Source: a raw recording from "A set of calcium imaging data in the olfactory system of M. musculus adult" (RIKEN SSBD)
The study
Two-photon GCaMP imaging of the living adult mouse olfactory system, from sensory neurons to mitral/tufted (M/T) cells, comparing activity during nasal airflow (natural breathing, artificial sniffing or continuous flow) and during odors at several dilutions.

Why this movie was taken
It is one of a series of short scans of the dorsal olfactory bulb of an anesthetized mouse, showing GCaMP3 in M/T cell dendrites in glomeruli. No odor is listed; sniff times and the airflow condition are unknown. Both panels show the same 509 x 56 µm strip, 0.66 µm per pixel. Top: gray fluorescence, fixed contrast, lightly smoothed. Bottom: dF/F against the mean of the whole movie, 5 µm blur: black no change, red +12%, yellow +32%, white +60% or more, blue -10%, cyan -20%. Colors are therefore relative to the movie's own average, not to a resting baseline, and the detector offset is not subtracted. 120 frames, 0.061 s apart, 0.0 to 7.3 s. Motion and bleaching are not corrected, and no breathing trace is available.

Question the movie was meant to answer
Without a listed odor, does calcium in M/T cell dendrites change over the recording, and if so where, when and with any regular timing?

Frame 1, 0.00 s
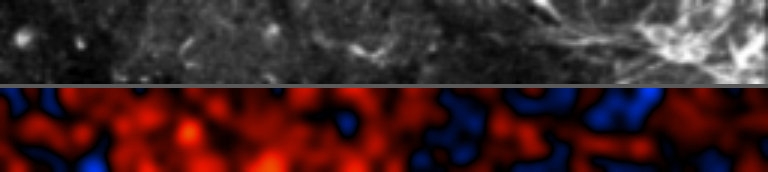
Mitral and tufted cells, the output neurons of the olfactory bulb, each typically send one apical dendrite into a glomerulus and branch there into a tuft. Sensory axons carrying the same odorant receptor converge on that glomerulus and excite the tuft with glutamate, while periglomerular and short-axon cells shape the response. Depolarization and spikes let calcium into the dendrites, where GCaMP3 brightens as it binds calcium and fades over a few hundred milliseconds, smoothing fast firing. Some sensory neurons also respond to the mechanical force of airflow, so sniffing can drive this pathway without added odor; the scan tests whether dendritic calcium varies, where, and in a regular rhythm.

Baseline GCaMP3 fluorescence shows two textures: dim, rounded neuropil areas, probably glomerular tufts, separated by darker gaps, and at one end a bright mesh of fibres converging like dendrites on a tuft. The dim neuropil already sits about 5% above the movie's average, with patches near 10%, while the bright mesh and neighbouring tissue are mixed, with patches below average. The dim neuropil may be partly active, perhaps late in an airflow response, but early bleaching could raise the first frame similarly, and small patches may be photon noise. One frame cannot establish rhythm.

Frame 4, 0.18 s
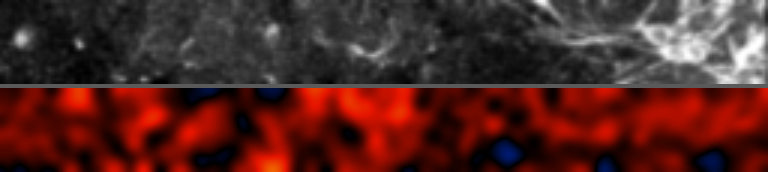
Calcium is probably rising in the dendrites of the bright mesh, so that most of the strip now sits modestly above the movie's average. The mesh and the fibres converging on it were mixed at first, became mostly positive within about 0.06 s, and reached about 7% above average at 0.12 s, easing to about 5% at 0.18 s. That pace suits GCaMP3 following a burst of M/T cell firing, perhaps driven by shared sensory input during airflow. The fibres do not visibly shift sideways, but a small change in focus could also brighten them together. Bleaching alone would dim the mesh, so it cannot explain this rise.

The dim neuropil stays elevated, with a slight gain around the curved fibre, while the darker gap beside it remains patchy. Most small patches rearrange between frames, as noise would, but one beside a small bright process persists throughout, at 16-23%, so it is less likely to be noise. No rhythm can be judged yet.

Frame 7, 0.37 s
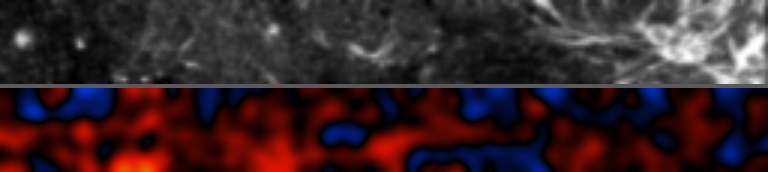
The tissue is coming down from its early peak, probably because M/T firing has eased and calcium is being pumped out of the dendrites. The mesh goes from about 5% above average at 0.18 s to about 1% below at 0.31 s, then turns back up by 0.37 s. GCaMP3 usually takes a few hundred milliseconds to fade completely, but a shallow ripple on a standing calcium level can fall this far in two or three frames, so the pace does not rule out calcium. The fibres move sideways by only about 0.1 µm, far too little to cause the dip; a change of focus remains possible.

The curved fibre's neuropil falls over the same frames, from about 7% to 2%, and the dim neuropil stays slightly above average, with bleaching probably adding to the decline. Beside the curved fibre, a small area falls below average, about 8% down at 0.31 s and 4% at 0.37 s, while its surroundings are not. The patch near the small bright process stays raised. One rise and fall cannot show rhythm.

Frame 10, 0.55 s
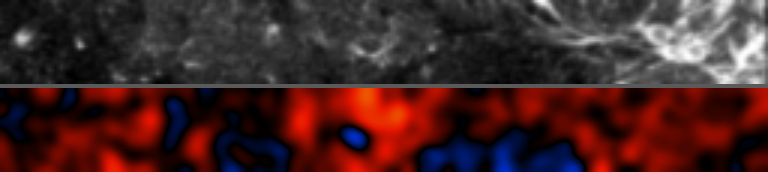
Calcium is probably rising in the dendrites of the glomerulus around the curved fibre, as a new round of excitation reaches its M/T tuft. Its neuropil climbs over three frames from about 4% to 8% above the movie's average, and to about 14% in its brightest parts, a plausible pace for GCaMP3. Neuropil farther from the mesh stays patchy, so the gain is local rather than strip-wide. The raised patch near the small bright process largely fades by 0.49 s.

The mesh also returns to about 4% above average by 0.49 s, some 0.3-0.4 s after its first rise. Anesthetized rodents commonly breathe at 2-4 Hz, and sensory and output neurons lock to that rhythm even without odor (PMC7378796), so airflow-driven input could explain the repeat; breathing-related focus change is the alternative. Two rises do not establish a rhythm. Part of the darker gap stays below average. The small area at one end of the curved fibre stays about 7-8% below average inside the rising tuft. The fibre has hardly moved, so this is probably a separate M/T process with its own, lower calcium level.

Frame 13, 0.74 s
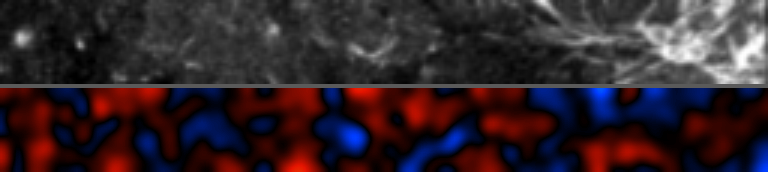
Calcium is probably clearing from the M/T tuft around the curved fibre as its excitation ends. This glomerulus holds about 7% above the movie's average at 0.61 s, eases to 6% at 0.67 s, then falls to about 2% by 0.74 s. The last step is quick for GCaMP3, so noise may sharpen it. Still, a rise, brief plateau and fall confined to one neuropil area fit a local dendritic response better than bleaching. Neuropil farther from the mesh stays patchy, without a matching rise and fall.

The mesh starts falling earlier, at 0.61 s, and only along one side; the opposite side stays raised. A split like this could mean that neighbouring tufts carry different input, or that the focus changes unevenly; sideways movement is too small to produce it. The mesh's two falls lie roughly 0.3-0.4 s apart, too few to establish a rhythm. The low spot on the curved fibre persists and deepens to about 10% below average as the surrounding signal declines, consistent with an M/T process at low calcium that does not follow its tuft.

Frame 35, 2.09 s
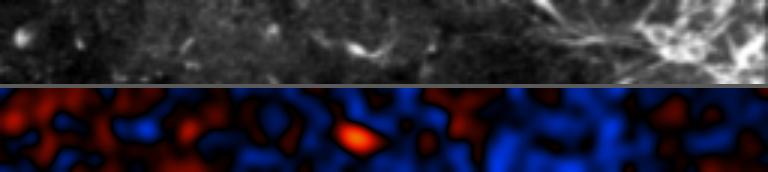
Calcium has probably surged in one short M/T segment at an end of the curved fibre. About 8% below the movie's average at 1.23 s, it passes average near 1.3 s, reaches about 28% above by 1.53 s, holds near 24-31% until 1.96 s, then eases to about 20% by 2.09 s. The segment, roughly 13 by 7 µm, brightens in place while the fibre's other limb does not and its surroundings return to or below average, so focus change is unlikely. Its size would fit a thick dendrite or a small cell body; external tufted cell bodies are ellipsoid and about 10 µm across (PMC7782477). A plateau longer than a breath-like cycle suggests sustained firing or prolonged local depolarization. Surrounding neuropil also rose at about 1.3 s, so shared glomerular input may have helped start the surge, but one sequence cannot show that it caused it.

The segment's earlier low level was therefore probably its resting state, below an average lifted by the surge.

The mesh rises near 0.86, 1.2, 1.53-1.59 and 1.90-1.96 s and dips after each. The roughly 0.36 s spacing, held since the first peak, makes a breathing-like rhythm likely.

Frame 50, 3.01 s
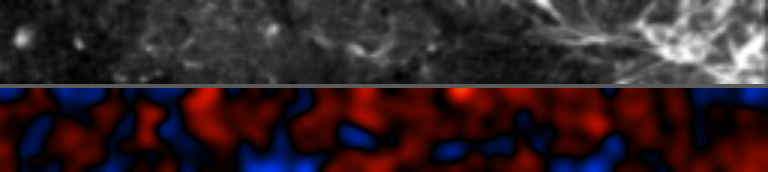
The M/T process at the end of the curved fibre is probably returning to rest, as firing or local depolarization ends and calcium is cleared. Its signal steps down from about 20% above the movie's average at 2.09 s to near average by 2.58 s, a pace that suits GCaMP3. By 3.01 s it lies about 5% below average while its surroundings are raised, which supports reading the early low spot as this process at rest. Its calcium is therefore not simply following the nearby tuft.

The dim neuropil takes a separate course. Much of it falls to about 4% below average by 2.58 s, then the part farthest from the mesh climbs within about 0.2 s to 3-4% above on average at 2.82 s, with one focus near 18%. The curved fibre's tuft rises later, to about 3% at 3.01 s, as the far part fades. Renewed sensory input arriving at different times could drive this, and bleaching cannot. A small site at the near edge of the dark gap also brightens, to about 19% at 2.64 s.

The mesh rises at 2.70 and 3.01 s and dips at 2.82 s. It is out of step with the far neuropil, so a uniform brightness change is unlikely, and it is weaker here than before but still on its breathing-like timing.

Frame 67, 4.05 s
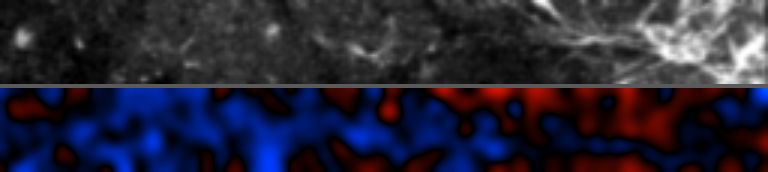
The M/T process at the end of the curved fibre is probably at rest through most of this interval, with little firing to bring calcium in. It lies roughly 13-19% below the movie's average from 3.31 to 3.93 s while its surroundings vary, then starts to recover, to about 7% below by 4.05 s. This long low period, about two breath-like cycles, supports reading the earlier plateau as a local event rather than part of each breath.

The broad gain in the dim neuropil has also ended. Most of it is patchy or about 2-4% below average by 3.31 s, and the part farthest from the mesh stays there, consistent with waning input and calcium clearance, though bleaching may contribute.

The mesh rises at 3.38, 3.68 and 4.05 s, keeping a spacing of 0.31-0.37 s. The curved fibre's tuft follows with a weaker ripple about one frame, or 0.06 s, later, while the far neuropil shows none. Glomeruli locked to different points of the breath, or not at all, would look like this, whereas tissue moving as one block would brighten them together. Airflow-driven calcium is therefore the likelier source of the rhythm, although uneven focus change is not excluded.

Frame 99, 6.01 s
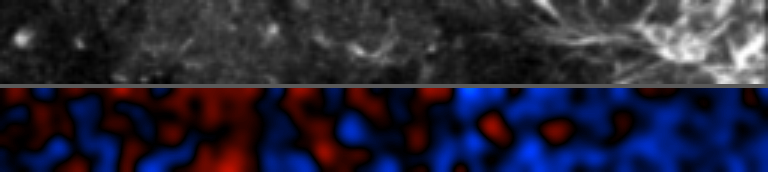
The M/T process at the end of the curved fibre has probably surged a second time, while calcium rose and fell in separate glomeruli around it. The process passes the movie's average by 4.17 s, holds about 15% above it from 4.36 to 4.91 s and about 10% until 5.28 s, then falls back to rest, about 8% below by 5.77 s. It again outlasts a breath-like cycle, and it starts about 2.8 s after the first surge.

In the neuropil farthest from the mesh, the part nearer the curved fibre climbs from about 4% below average at 4.29 s to 8% above at 4.54 s, with a focus above 20%, and is back to average by 4.78 s. It stops sharply short of the curved fibre's tuft, as expected of one glomerulus answering a volley of sensory input. The curved fibre's own tuft rises later, to about 7% at 5.58 s, and is slightly below average by 5.83 s. These late gains show that bleaching alone did not set the earlier decline. The lower edge of the dark gap also brightens near 4.78 and 5.21 s.

The mesh peaks at 4.42, 4.78, 5.15, 5.52 and 5.89 s, keeping the 0.37 s spacing. The local tuft events do not recur at that interval, so they seem to ride on the breathing-like ripple rather than belong to it.

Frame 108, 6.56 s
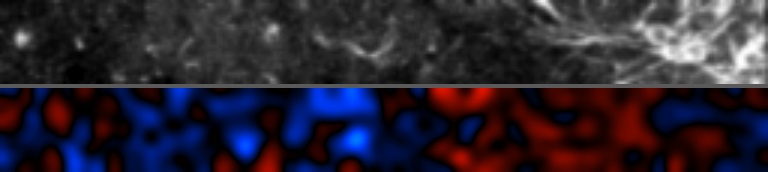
Calcium in the M/T tuft around the curved fibre is probably back at a low level, as excitation wanes and pumps clear the dendrites. Its neuropil goes from mixed at 6.01 s to about 4-5% below the movie's average by 6.13 s and stays below through 6.56 s, outlasting one 0.37 s cycle, so a momentary tissue shift is unlikely. The neuropil farther from the mesh also turns patchy or slightly low. The M/T process at the fibre end remains lowest, roughly 10-17% down, with no new surge.

The darker gap and the fibres converging on the mesh move the opposite way, with gains of a few percent that peak near 6.20 and 6.56 s, and up to about 5% along the gap's lower edge. Bleaching or a uniform brightness change cannot explain that split; weak dendritic calcium or slow focus drift could.

The mesh and its converging fibres are low at 6.01 and near 6.38 s, so the breathing-like spacing continues. The tuft's low average does not argue against calcium in the mesh: neighbouring glomeruli can receive different drive, and a ripple of a few percent can continue on top of a low mean level.

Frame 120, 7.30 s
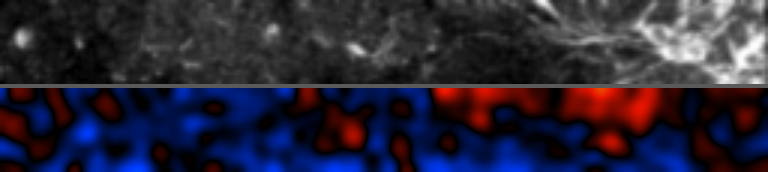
Calcium probably rises in the M/T tuft just beyond the curved fibre, away from the mesh, before it recovers in the fibre's own tuft. A focal rise of about 23% at 6.63-6.69 s, by the small bright process that was raised at the start, spreads into a gain of about 5% in the adjoining neuropil by 6.81 s. The fibre's tuft is then about 6% below average, meeting it at a sharp border, as expected if two glomeruli receive different input. By 6.93 s both are slightly raised, and by 7.18 s most of the strip is low again, a fall that noise may sharpen.

A short stretch among the fibres converging on the mesh also brightens by 10-16% from 6.81 to about 7.05 s, across a full breath-like cycle, so it is probably a local dendritic calcium event.

The M/T process at the fibre end climbs in place from about 16% below average at 6.69 s to 8% above by 7.30 s, with a brief dip at 7.12 s. This may start a third surge, about 2.8-3.0 s after the second began, but the scan ends there.

The converging fibres are raised at 6.93 and 7.30 s, keeping the 0.37 s spacing. Tuft events thus look irregular, the process cycles slowly, and the mesh keeps a breathing-like beat that is probably at least partly calcium.

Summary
Sensory axons excite M/T dendrites within glomeruli, and GCaMP3 reports the resulting calcium with some lag. Here three kinds of change overlap. First, the bright mesh, the fibres converging on it and the upper edge of the dark gap rise and fall by a few percent about every 0.36 s (2.8 Hz) from start to end. The curved fibre's tuft carries the same rhythm about 0.06 s later; the neuropil farthest from the mesh does not.

Second, an M/T process, or perhaps small cell body, at the fibre's end cycles slowly. It was low from about 0.3 to 1.2 s, surged to about 30% above the movie's average from 1.5 to 2.0 s, fell to 13-19% below from 3.2 to 3.9 s, held a second plateau of 10-15% from 4.3 to 5.3 s, was low from 6.0 to 6.9 s, and was rising when the scan ended.

Third, single glomeruli brightened briefly by about 3-8%: the fibre's tuft near 0.55, 1.3, 3.0, 5.58 and 6.95 s, and the farther neuropil near 1.35, 2.8 and, most strongly, 4.54 s. The whole strip also began about 3-6% high and settled within seconds, as three other scans of the series did, so bleaching probably shaped the early decline.

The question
Largely yes. Without a listed odor, fluorescence changes in M/T dendrites, and calcium is the likeliest cause. The 0.36 s rhythm is regular, over about 20 cycles. It stops or changes phase at borders between neuropil areas, and a similar 2.7-2.8 Hz rhythm appears in patches in three other scans. The tissue also shifts at this rate, by under 0.1 µm, which fits breathing, but that predicts under 0.2% brightness change against the 2% or so seen. Axial focus change could still contribute. Elsewhere, sensory neurons and M/T cells lock to breathing without odor in anesthetized mice (PMC7378796). The process's rises near 1.35, 4.2 and 7.2 s are 2.8-3.0 s apart, too few to prove a rhythm. The glomerular events have no clear period. Without an airflow record, the movie cannot say whether airflow drives any of these.

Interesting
1. Neighbouring glomeruli seem to follow the breath at different phases: the curved fibre's tuft lags the mesh by about 60 degrees in each third of the scan, and the far neuropil is not locked. Different sensory input, or mitral versus tufted cells, could explain it. Confidence is moderate. Test by recording airflow, diverting or stopping it, and adding a calcium-insensitive reference dye.

2. The M/T process cycles every 2.8-3.0 s, with plateaus near one second. This could be intrinsic bursting, since mitral cells in slices alternate bursts and silence through their own membrane properties (PMC8982644), or slow network input. I am confident of the changes, because the rest of the fibre stays steady and focus drift is therefore unlikely, but not of the cause. Test with longer scans and glutamate-receptor blockers.

3. The far neuropil's rises, near 1.35, 2.8, 4.5, 5.6 and 6.8 s, all fall within about 0.4 s of the process switching up or down. Shared input might trigger both. Confidence is low, because the last two rises are weak, the overall correlation is near zero and I chose the times afterward. Test across many scans, then block GABA receptors.

